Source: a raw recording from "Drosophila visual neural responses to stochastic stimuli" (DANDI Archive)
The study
The authors image neurons of the motion-detection circuit in the optic lobe of living fruit flies by two-photon microscopy. They alter ion channel expression in single cell types to ask how the timing of the inputs to the direction-selective T4 and T5 cells relates to the speed tuning of motion detection.

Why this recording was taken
It is one of many, covering different manipulations and controls; nobody chose it for what it shows, so it may be uneventful. This female fly overexpresses the potassium channel slowpoke in Tm3, an excitatory medulla input to T4. The single grey panel shows GCaMP6f in Tm3 neurons (excitation 930 nm), brighter when calcium rises. Visual stimuli were used in the session, but what was shown during this clip is not stored. Horizontal stripes or uniform flicker are probably stray stimulus light. The clip is 195 frames over 59.69 s, each averaging 4 raw frames (3983-4762 of 11577), about 0.31 s apart; this assumes 13 Hz, though the series header says 3 Hz. Frames appear already motion-corrected, and 67 raw frames were shifted back, so black margins and jumps can occur. Smoothing 1 px; fixed contrast, gamma 0.9; enlarged 2x; no bleaching correction. Scale not recorded; orientation may be rotated or mirrored.

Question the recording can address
Does Tm3 fluorescence change during the clip and, if so, where, when and for how long, apart from movement and stray light?

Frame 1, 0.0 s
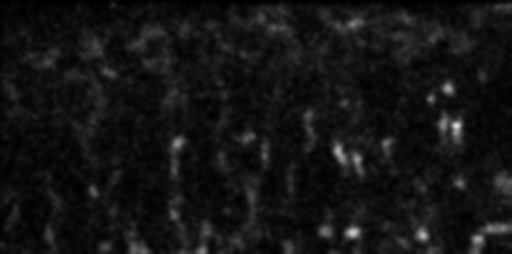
Tm3 neurons here form a repeating array across the medulla, their processes running roughly parallel as narrow vertical strands with brighter swellings, as expected of cells that serve neighbouring points in visual space. From other work, Tm3 responds to brightness increments: lamina inputs, chiefly L1, drive it, and its probably cholinergic terminals in the deep medulla excite T4. Each Tm3 arbor spans several columns rather than matching one (PMC5435463). T4 compares signals that differ in timing across neighbouring columns, so the time course of Tm3 helps set which speeds it prefers.

Slowpoke is a BK channel, opened by depolarisation together with calcium. Extra channels would probably repolarise Tm3 sooner and make its responses briefer or smaller, but this clip alone, without a control, cannot test that.

At present the signal is sparse: a few paired segments and a row of compact spots, probably varicosities or terminals, stand out, while most strands and the fine mesh at one margin are dim. GCaMP6f brightness also depends on expression and on how much of a process lies in the focal plane, so one frame cannot say which cells are active, nor whether the population is at rest. This frame is a starting level, not a proven resting baseline.

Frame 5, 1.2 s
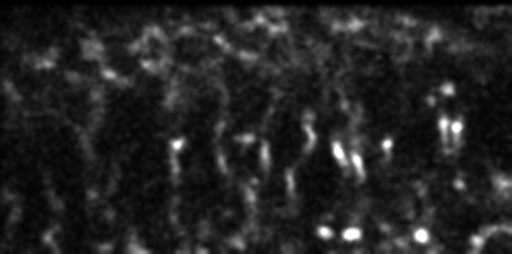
Tm3 neurons across much of the array probably raised their calcium together, late in this interval. For the first 0.6 s they crept up only slightly; by 1.2 s the paired segments, the row of compact swellings, several strands and the marginal mesh were all about twice as bright or more. The gaps between them gained very little light, which argues against stray light as the main cause. A near-synchronous rise over many columns would fit a widespread brightness increment driving Tm3 through its lamina inputs, but the stimulus is unknown. Depolarisation would open voltage-gated calcium channels. The swellings gained most in absolute light, but thin strands and mesh rose by a similar or larger factor, so the calcium response is not evidently stronger at the swellings, which may simply hold more indicator.

At 0.9 s the array appears twice in one averaged frame, probably because some raw frames were realigned by a fixed step, so the onset cannot be timed finely. A small focus change may contribute, since a lower strand segment dimmed, but focus alone poorly explains so many structures brightening at once. Whether the signal decays will help decide.

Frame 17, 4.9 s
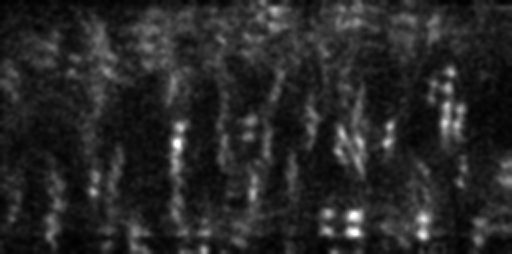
Tm3 calcium fell and then recovered across much of the array, which supports reading the earlier rise as activity rather than a lasting change of focus. The terminals and strands stayed bright through 1.8 s, eased by 2.5 s, were clearly dimmer at 3.1 s and had brightened again by 3.7 s, keeping their positions and shapes throughout. The fall was uneven: the paired swellings lost half or more of their signal while the row of spots at the opposite margin from the mesh (called deep here, though orientation is not recorded) lost only about a third, which a simple drop in illumination would not readily produce.

Probably the lamina drive to Tm3 lapsed, pumps and buffers cleared calcium within a few hundred milliseconds, and renewed depolarisation reopened calcium channels. Alternating light and dark could pace this, but the stimulus is unknown, and without a control it says nothing about slowpoke.

By 4.9 s each swelling appears twice along its strand. The two copies are separated by the same step as at 0.9 s, so this is probably realignment within the averaged frame rather than tissue moving; its dimmer swellings are not evidence of falling calcium.

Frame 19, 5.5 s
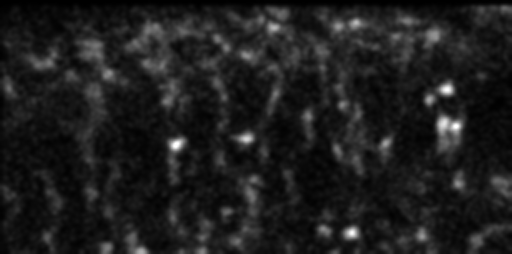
Tm3 calcium probably began to fall in many columns as this spell of activity ended. The doubling is gone and the array lies exactly where it did before 4.9 s, so the two moments can be compared directly. Between 4.6 and 5.5 s the slanting pair of segments, the deep spots and the lower part of one long process lost roughly half of their light, and strands dimmed over the next third of a second. The far pair of segments, near the two small swellings, stayed bright, and a few compact swellings stood out as single spots as bright as before.

Because those swellings kept their place, shape and brightness, neither displacement nor a drop in illumination readily explains the loss elsewhere. Withdrawn excitation followed by calcium clearance would fit. Clearance may be faster in thin neurites, where surface-to-volume ratio is high, or the columns of the far pair may have kept their drive longer. This differs from the dip near 3 s, when the far pair fell strongly and the deep spots less. A small axial shift is not excluded.

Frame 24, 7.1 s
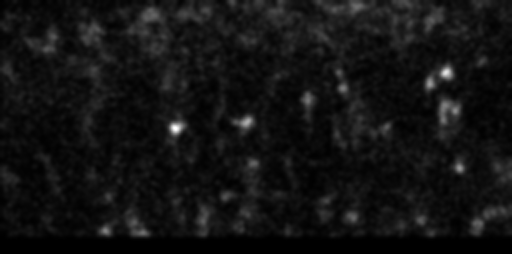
Tm3 calcium kept falling across most of the array and then stayed low. The strands, the marginal mesh, the slanting segments and now the far pair dimmed from 5.5 to about 6.2 s while holding their positions, then changed little through 7.1 s. At 7.1 s the array jumps along the strands, but a blank band of the same width appears at the edge and no structure changes shape, so this is probably realignment of the recording, not the brain moving. It also comes after the loss and cannot have caused it. Slow axial drift remains possible.

A few compact swellings, including the small pair above the far segments, stayed bright with the same shape. They may hold more indicator or higher resting calcium, so their brightness need not mean ongoing activity.

Probably the excitatory drive to Tm3 lapsed, and pumps and exchangers outpaced calcium entry. The decay over several hundred milliseconds also includes slow calcium release by GCaMP6f, so it cannot be read as Tm3's voltage time course or as an effect of slowpoke.

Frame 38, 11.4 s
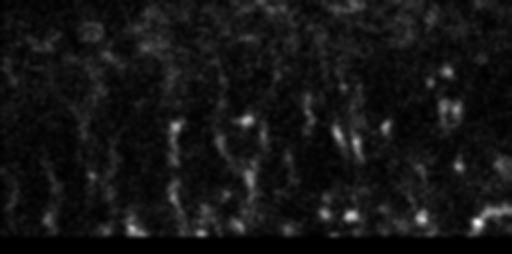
Tm3 signal stayed low for about two more seconds, with the far pair fading further, then rose across much of the array between 9.5 and 9.8 s. Whole strands, the slanting segments and the deep spots were bright by 10.1 to 10.5 s. The signal then sagged: by 11.1 s the far pair had fallen almost to its quiet level while the slanting segments and deep spots kept most of their gain, and by 11.4 s the far pair had begun to recover.

Renewed lamina drive could have reopened calcium channels in many columns, with excitation lapsing sooner in some processes than others. The frames at 9.5 and 9.8 s are doubled along the strands by the realignment step, which blurs the onset, but from 10.1 s structures are single and in the place they held during the quiet period, so the rise itself is not a displacement.

Several compact swellings behaved differently: they ended dimmer than in the quiet period, although neurite below one of them had appeared. A change of focal plane may therefore contribute, or those sites may lose calcium when their neighbours gain it; one rise cannot separate these.

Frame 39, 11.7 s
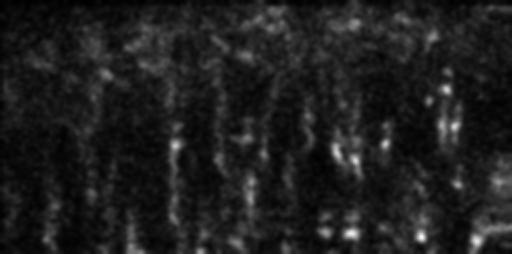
Tm3 calcium probably rose again across the population within this third of a second, recovering from the sag near 11 s. The slanting segments, the far pair, the deep spots, the strands and the marginal mesh all gained, by roughly 40 to 70 per cent, even though their light is divided between two positions in this averaged frame. Splitting alone would make each structure fainter, so the true gain is probably larger.

The array appears to jump along its strands, with faint second copies of the deep spots and several swellings. The step matches the width of the blank band that disappears at the edge, so it probably reflects realignment of raw frames and says nothing about the fly moving.

A return of excitation to columns that had briefly lost it, reopening calcium channels, would fit. The single-frame jump in apparent position means that the exact size and timing of the rise need a settled frame.

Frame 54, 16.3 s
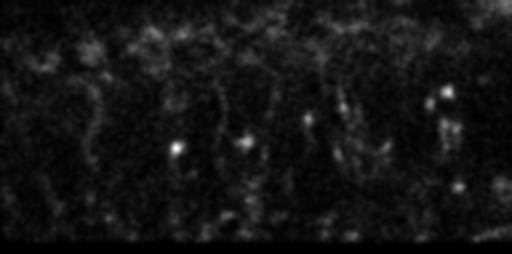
Tm3 calcium probably peaked near 13.2 s and then fell unevenly to a quiet state by 16.3 s. At 12.0 and 12.3 s, with single copies of every structure, the far pair and its neighbours were still bright, so the gain at 11.7 s was real. By 13.2 s segments, strands, deep spots and marginal mesh brightened together in place, which favours widespread depolarisation over a focus shift. Most structures dimmed by 14.2 s and partly recovered at 14.8 s. The slanting segments and deep spots then faded by 15.4 s while the far pair brightened, and that pair was dim by 16.3 s.

Columns may receive lamina drive at different times, with calcium cleared once drive lapses. However, neurite below one swelling vanished while the swelling stayed bright and compact, reversing the change near 9.8 s. The widening black margin shows that registration was compensating for movement, so axial displacement could accompany it. Yet this pattern also resembles the earlier quiet period, so low calcium in neurites beside indicator-rich swellings remains equally plausible.

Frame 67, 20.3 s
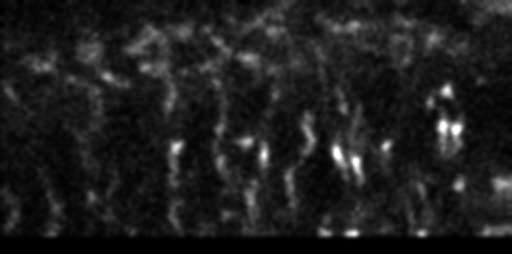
Tm3 neurons stayed quiet for over three seconds, then raised their calcium together in many columns between 19.7 and 20.3 s. The neurites faded slightly to a low near 19.1 s, and a few segments had begun to brighten by 19.7 s. By 20.3 s both slanting segments, the far pair, the deep spots and many strands were bright, while the gaps stayed dark.

This is the cleanest rise so far: structures kept their places without doubling. Neurite reappeared below a swelling that stayed fixed and compact, so local calcium entry explains it better than displacement, though axial shift is not excluded. The persistent swellings gained only about a quarter while the slanting segments and far pair roughly tripled, which fits indicator-rich sites whose light reports little of this response.

Renewed lamina drive probably depolarised Tm3 and opened calcium channels. Active spells of about five to six seconds have now twice been followed by roughly three to four quiet seconds. That suggests stimulus blocks, but the stimulus is unknown.

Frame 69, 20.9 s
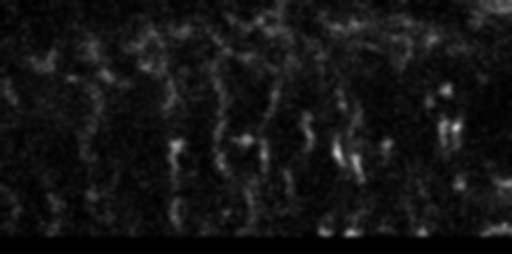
Tm3 signal started to fall within about 0.3 s of its bright state at 20.3 s, and nearly every structure took part. By 20.6 s the lower strands and one deep spot had lost about a third, while the slanting segments, the far pair and the mesh had lost roughly a tenth to a quarter. By 20.9 s the far pair had lost half or more, and the slanting segments and deep spots two fifths, though the slanting segments remained well above the gaps.

Falling calcium probably contributes, with excitation lapsing and pumps clearing thin neurites first; similar dips interrupted earlier active spells, so this need not be the start of a quiet period.

Calcium is not the whole explanation, however. The small swellings above the far pair, which stayed bright through earlier quiet spells, lost almost half of their light, and one strand near the middle became slightly clearer. A small axial shift could do both, even without obvious lateral movement. The alternative is that those swellings do carry some calcium signal, so I may have been too quick to treat them as steady.

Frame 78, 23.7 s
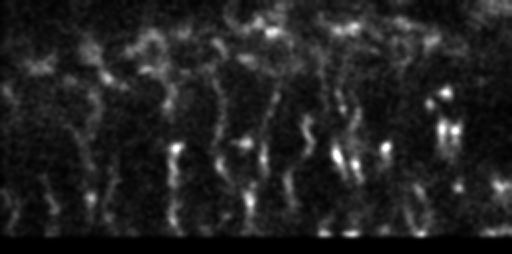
Tm3 calcium sank through most of the array to a low near 22.2 s, then probably climbed again in many columns, fastest between 22.8 and 23.7 s. Strands, slanting segments, the far pair and the marginal mesh brightened together in nearly the same places while the gaps stayed dark, which argues against stray light. Renewed excitation reopening calcium channels would fit. Neurite below the bright swellings dimmed but never vanished as it had in the quiet periods, so this looks more like the brief dips within earlier active spells.

The small swellings above the far pair faded and recovered with the rest, which weakens my view that they are nearly steady; they may carry calcium signals too. Such shared scaling could also come from a change of focus or light collection. Tissue motion blurred the array at 21.5 s, but the later low was sharper, so blur alone does not explain it.

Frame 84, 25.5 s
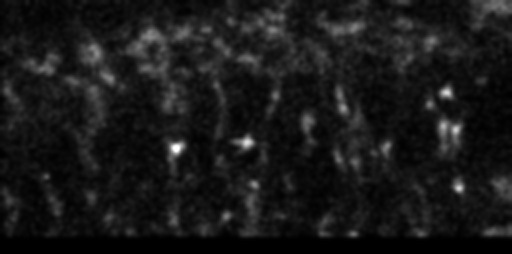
Tm3 calcium probably fell across most of the array, ending an active spell of about five to six seconds. Strands and slanting segments stayed bright through 24.3 s, faded from 24.6 s, and by 25.5 s the slanting segments, deep spots and most lower neurites were only faint, with little lateral displacement and no doubling. Neurite below the compact swelling nearly vanished while the swelling stayed bright, the same state as in the earlier quiet periods. Loss of excitatory drive, followed by calcium clearance and slow GCaMP6f decay, would explain this gradual decline.

The far pair behaved differently: it dimmed by 24.9 s, then partly recovered while its neighbours kept falling. Its columns may have received separate drive, as near 15.4 s.

Axial movement may still contribute, because the central horizontal swelling and one upper strand segment became clearer as most neurites faded. The small swellings above the far pair changed little this time, so their shared dip near 22 s may have owed more to focus than to calcium.

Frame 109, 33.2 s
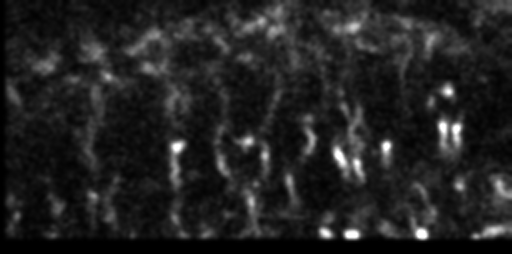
Tm3 calcium fell to its lowest level by 28.0 s, stayed low through 29.5 s, then began to rise at 30.1 s and was high across many columns by 30.8 s. The far pair faded last, between 26.8 and 28.0 s. The slanting segments, far pair, deep spots, strands and neurite below the compact swelling then brightened in place, without doubling and with dark gaps between them. Tm3 eased at 32.0 s and was bright again at 33.2 s, much like the dips within earlier spells.

The last three onsets, near 9.8, 20 and 30 s, are about 10 s apart on the assumed clock; the first spell was already rising when the clip began, so its onset cannot be timed, but it ended near 5.5 s, 10 s before the next one ended. Such repetition favours blocks of visual drive reopening calcium channels, with cells clearing calcium between blocks; the stimulus remains unknown.

The swelling below the far pair and the central horizontal one dipped by about a fifth at 30.1 s, as neurites began to brighten, but both were bright again by 33.2 s, so a small transient axial shift may contribute. The compact swelling also dimmed during the quiet period, further weakening my view that such sites are steady.

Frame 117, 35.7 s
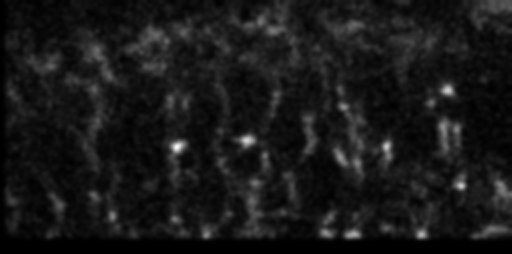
Tm3 calcium stayed raised in most columns until 35.1 s, then probably fell quickly, ending a spell of about five seconds. The slanting segments, far pair, strands and neurite below the compact swelling lost a third to a half of their light between 35.1 and 35.4 s, and the marginal mesh and most of these dimmed further by 35.7 s, with little lateral displacement and no doubling. The far pair fell with its neighbours this time, so its late fading is not a fixed property of those columns.

Active spells have now ended near 5.5, 15.5, 25 and 35 s, about 10 s apart like the onsets, which strengthens the case for timed visual drive being withdrawn and calcium then being cleared.

The central horizontal swelling brightened by about a fifth just before and as the neurites faded, as it did near 25 s. An axial shift could do this, but its recurrence leaves open a real opposite calcium response at that site.

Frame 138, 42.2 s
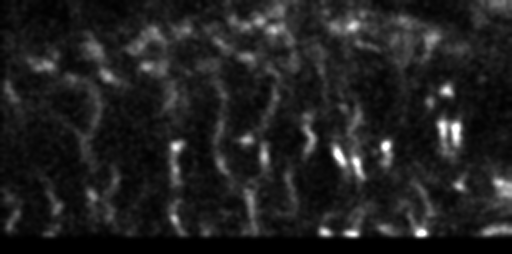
Tm3 neurons stayed quiet for about four seconds, then raised their calcium again in many columns, starting near 40 s. Neurites were faintest from about 36.9 to 38.8 s. By 40.0 s the slanting segments and far pair had begun to brighten, and they gained more by 40.3 s. They then sagged at 40.9 s, the far pair almost to its quiet level and the small swellings with it, before becoming intense at 41.2 s as strands brightened along their length. The deep spots and marginal mesh gained further by 42.2 s, so the signal built in steps and unevenly across the array.

This fourth onset in a row near a 10 s spacing makes timed visual drive the likeliest cause, with depolarisation reopening calcium channels, although the stimulus remains unknown and slowpoke's role untested.

The compact swelling and the central horizontal one lost about a fifth of their light by 40.0 s, while most neurites were still faint, but both had recovered by 42.2 s. Fixed lateral positions do not exclude an axial shift, and this recovery while neurites are bright makes a lasting opposite calcium response unlikely.

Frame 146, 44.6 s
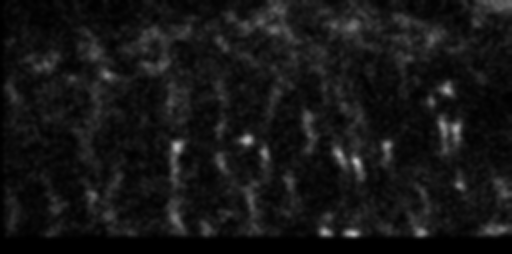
Tm3 signal dipped, recovered and dipped again, and whether this spell is ending at 44.6 s is not settled. Nearly every structure dimmed between 42.2 and 42.5 s, including the deep spots and the small swellings above the far pair. The slanting segments had regained some of their signal by 43.7 s, and at 44.0 s they, the deep spots and much of the far pair came close to their earlier brightness. All then faded through 44.6 s, along with the strands and marginal mesh, in nearly the same places.

Partial lapses in excitation separated by a renewed depolarisation would fit, with cells clearing calcium after each. Earlier spells ended near 25 and 35 s, so an ending about now would support repeated visual drive, but neurite below the compact swelling is still visible and the quiet state is not yet reached.

The central horizontal swelling stayed nearly level as its neighbours faded, whereas the small swellings above the far pair sank with them. Their shared dimming could come from slight blur or a focus change as well as from calcium, and this single plane cannot separate these.

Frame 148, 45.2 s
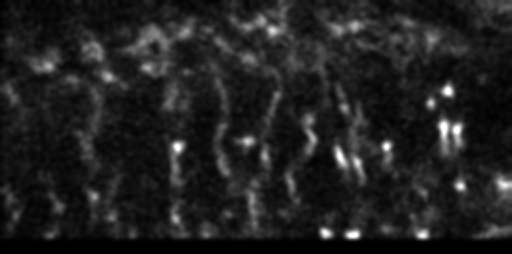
Tm3 structures regained brightness across most of the array within about 0.6 s, so the active spell had not ended at 44.6 s. The gain came in two steps. By 44.9 s the slanting segments, neurite below the compact swelling and the deep spots had recovered, by a quarter to more than a half, while the far pair and the small swellings barely changed. By 45.2 s the far pair had about doubled, and the small swellings above it, the strands and the marginal mesh became much brighter and sharper.

The first step is selective and resembles the earlier calcium rises. The second includes sites that usually vary little: the small swellings and the one below the far pair gained more than half, and hazy swellings turned compact. The tissue steadying or returning to focus probably adds to that step.

The far pair's gain runs along its length and exceeds that of the small swellings beside it, so calcium entry in those columns, later than in their neighbours, remains likely. The next steady frames should show whether the neurites stay bright.

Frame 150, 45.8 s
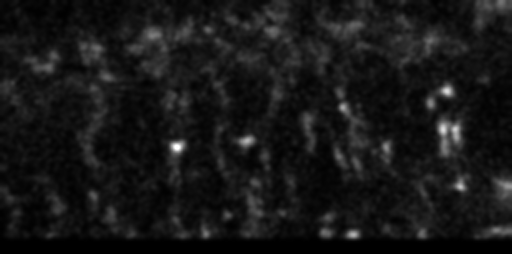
Tm3 calcium probably fell across most columns, which settles the question left at 45.2 s: the neurites did not stay bright, so this spell appears to be ending near 45.5 s, about 10 s after the last one. The slanting segments, the strands, neurite below the compact swelling and the deep spots had already dimmed by 45.5 s, while many remained well defined, so blur alone does not explain the loss. All but that neurite, already near its quiet level, dimmed further by 45.8 s. A drop over a few hundred milliseconds fits withdrawn excitation, calcium clearance and GCaMP6f decay.

The far pair kept nearly all of its light at 45.5 s and lost about a third by 45.8 s, again lagging its neighbours as near 5.5, 15.4 and 25 s. The compact swelling held its light and the central horizontal one nearly so, which means that illumination did not simply fall.

The array stays in place and single through both steps, with the far pair and the small swellings still sharply shaped, so the decline does not depend on lateral movement; a slight axial shift remains possible.

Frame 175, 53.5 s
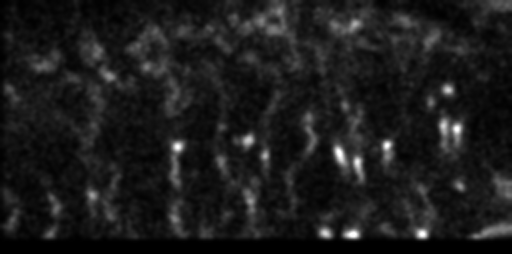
Tm3 neurons completed another quiet-to-active cycle, with calcium probably rising again in many columns near 50 s. The slanting segments, far pair, strands and deep spots sank to a low around 47 to 48 s, and the slanting segments had gained only slightly by 49.8 s. By 51.1 s they were bright, together with the far pair, the deep spots and neurite below the compact swelling, without lateral displacement or doubling. Brightness peaked at 52.0 s, sank sharply by 52.6 s, most of all in the far pair, and had largely returned by 53.5 s. This onset, again about 10 s after the last, further supports timed visual drive reopening calcium channels, and the dip recalls those about two to three seconds into earlier spells, although the stimulus is unknown.

The compact and central horizontal swellings and the one below the far pair dimmed at this onset while neurites brightened. Yet at 52.0 s and again by 53.5 s the first two were bright while neurites were bright, and at 52.6 s they dimmed along with them, so neither is a mirror of Tm3 activity. Transient axial shifts could explain this; a local calcium response also remains possible.

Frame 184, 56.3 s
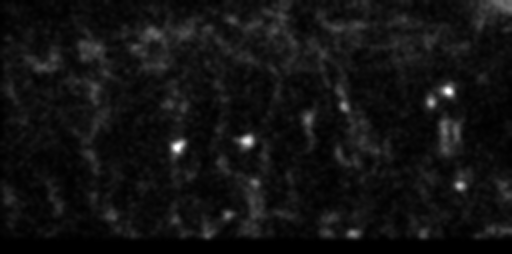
Tm3 calcium probably fell across most columns after 54.8 s, ending this spell about 10 s after the previous one ended. The slanting segments, the swelling beside them and neurite below the compact swelling had dimmed by 55.4 s, whereas the deep spots held until then and dropped by 56.0 s. The far pair lagged again, fading mainly between 56.0 and 56.3 s. Structures kept their places without doubling, so withdrawn visual drive followed by calcium clearance and slow GCaMP6f decay remains the best explanation. The lag could mean later loss of drive or slower clearance in those columns.

A brief dip at 54.2 s had largely reversed by 54.5 s. It also dimmed the compact swellings, so motion or focus may have contributed.

During the final fall, the central horizontal swelling, the small swellings above the far pair and one upper strand swelling brightened or sharpened. An axial shift accompanying the calcium fall would explain this, but local opposite responses remain possible.

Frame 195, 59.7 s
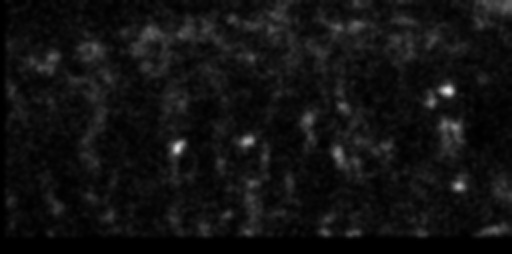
Tm3 neurons stayed in the quiet state, with no clear new population-wide calcium rise. Most strands and deep spots remained faint, with a low near 58.5 s. The far pair and slanting segments gained slightly at 59.1 s, but the far pair had mostly eased again by 59.7 s, so this is little larger than their flicker through the quiet period. One slanting segment about doubled in the last frame while its partner did not; a single frame cannot show whether a new rise was starting. Drive to Tm3 is probably still absent and calcium near rest. The next onset would be due near 60 s, just as the clip ends, so its timing cannot be tested.

The central horizontal swelling dimmed after 56.3 s while neurites stayed quiet, so its brightening during the last fall was transient and is poor evidence for an opposite calcium response; small axial shifts explain it better.

Overall, Tm3 fluorescence rose in many columns for spells of about five seconds, recurring every 10 s, with the first already under way as the clip began. Timed visual drive is the likeliest cause, with small focus changes probably contributing, but slowpoke's effect cannot be judged without a control.

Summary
Tm3 neurons form a repeating array across medulla columns. From other work, lamina inputs, chiefly L1, excite Tm3 when brightness increases, and Tm3 then excites T4 (PMC5435463). Depolarisation lets calcium in, which GCaMP6f reports with a lag.

Here Tm3 calcium probably rose together in many columns, in six spells of about five seconds, one every 10 s. The first was already under way at 0 s, strengthened by 1.2 s and ended near 5.5 s; later ones ran from about 9.8 to 15.4 s, 20 to 25 s, 30 to 35 s, 40 to 45.5 s and 50 to 55.5 s. The slanting segments were about 3.5 times brighter in spells than between them; strands, far pair, deep spots and marginal mesh also brightened, with brief dips inside spells. Timed visual drive, followed by its withdrawal and calcium clearance, is the likeliest cause. The jumps and doubled frames near 0.9, 4.9, 7.1, 9.8 and 11.7 s share one fixed step that matches a blank band at the edge, so they probably come from realigning raw frames, not from the brain moving. Durations depend on the assumed 13 Hz; at 3 Hz they would be about four times longer.

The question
The movie answers this largely. Tm3 fluorescence changed in many columns, for about five seconds every 10 s. The rises at 19.7-20.3, 30.1-30.8 and 50-51.1 s are the best evidence, because structures brightened in place, without doubling, while the gaps gained less than a tenth as much light as the slanting segments; 23.7 s shows the active state and 59.7 s the quiet one. The fall at 35.1-35.7 s is similarly clean. Stray light cannot readily explain this, though it could add to the faint rise in the gaps. Blur occurs at 21.5 s and perhaps 44.6 s, slow drift follows 13.5 s, and axial shifts are never excluded. A different fly with slowpoke knocked down in Tm3, recorded over the same stretch of its session, shows spells that begin and end within about half a second of most of these. The rhythm therefore very probably comes from the stimulus protocol, not from slowpoke or this fly's behaviour. The stimulus itself is unknown, and slowpoke's effect on response size or timing cannot be judged from these clips.

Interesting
1. The far paired segments often faded after their neighbours (near 5.5, 15.4, 25, 45.5 and 56 s, by a few tenths of a second to about one second), but hardly near 35 s. Their columns may lose drive later, or clear calcium more slowly. Confidence is moderate that the lag is real and low on cause. Mapping receptive fields with local flashes, while tracking focus, would test this.

2. Brief dips interrupted the spells, often one to three seconds after onset (3.1, 11.1, 22.2, 32.0, 42.5 and 52.6 s). They could reflect stimulus structure, inhibition or adaptation. In the knock-down fly the fluctuations inside matching spells partly agree, after a shift of about half a second, which favours stimulus structure. Yet most dips also dimmed swellings that stay bright in the quiet state, so focus may add. Confidence is low to moderate. Aligning many trials to the stimulus, with a calcium-insensitive second fluorophore, would help.

3. A few compact swellings stayed bright while neighbouring neurite nearly vanished (25.5 and 59.7 s). Averaged over spells they were hardly brighter than in the quiet state, and some dimmed by about a fifth at the onsets near 30, 40 and 50 s before recovering. They may hold more indicator, keep higher resting calcium, or belong to cells with little response. Confidence is moderate for persistence and low for opposite responses, because axial shifts could mimic them. Volumetric ratiometric imaging would separate these.

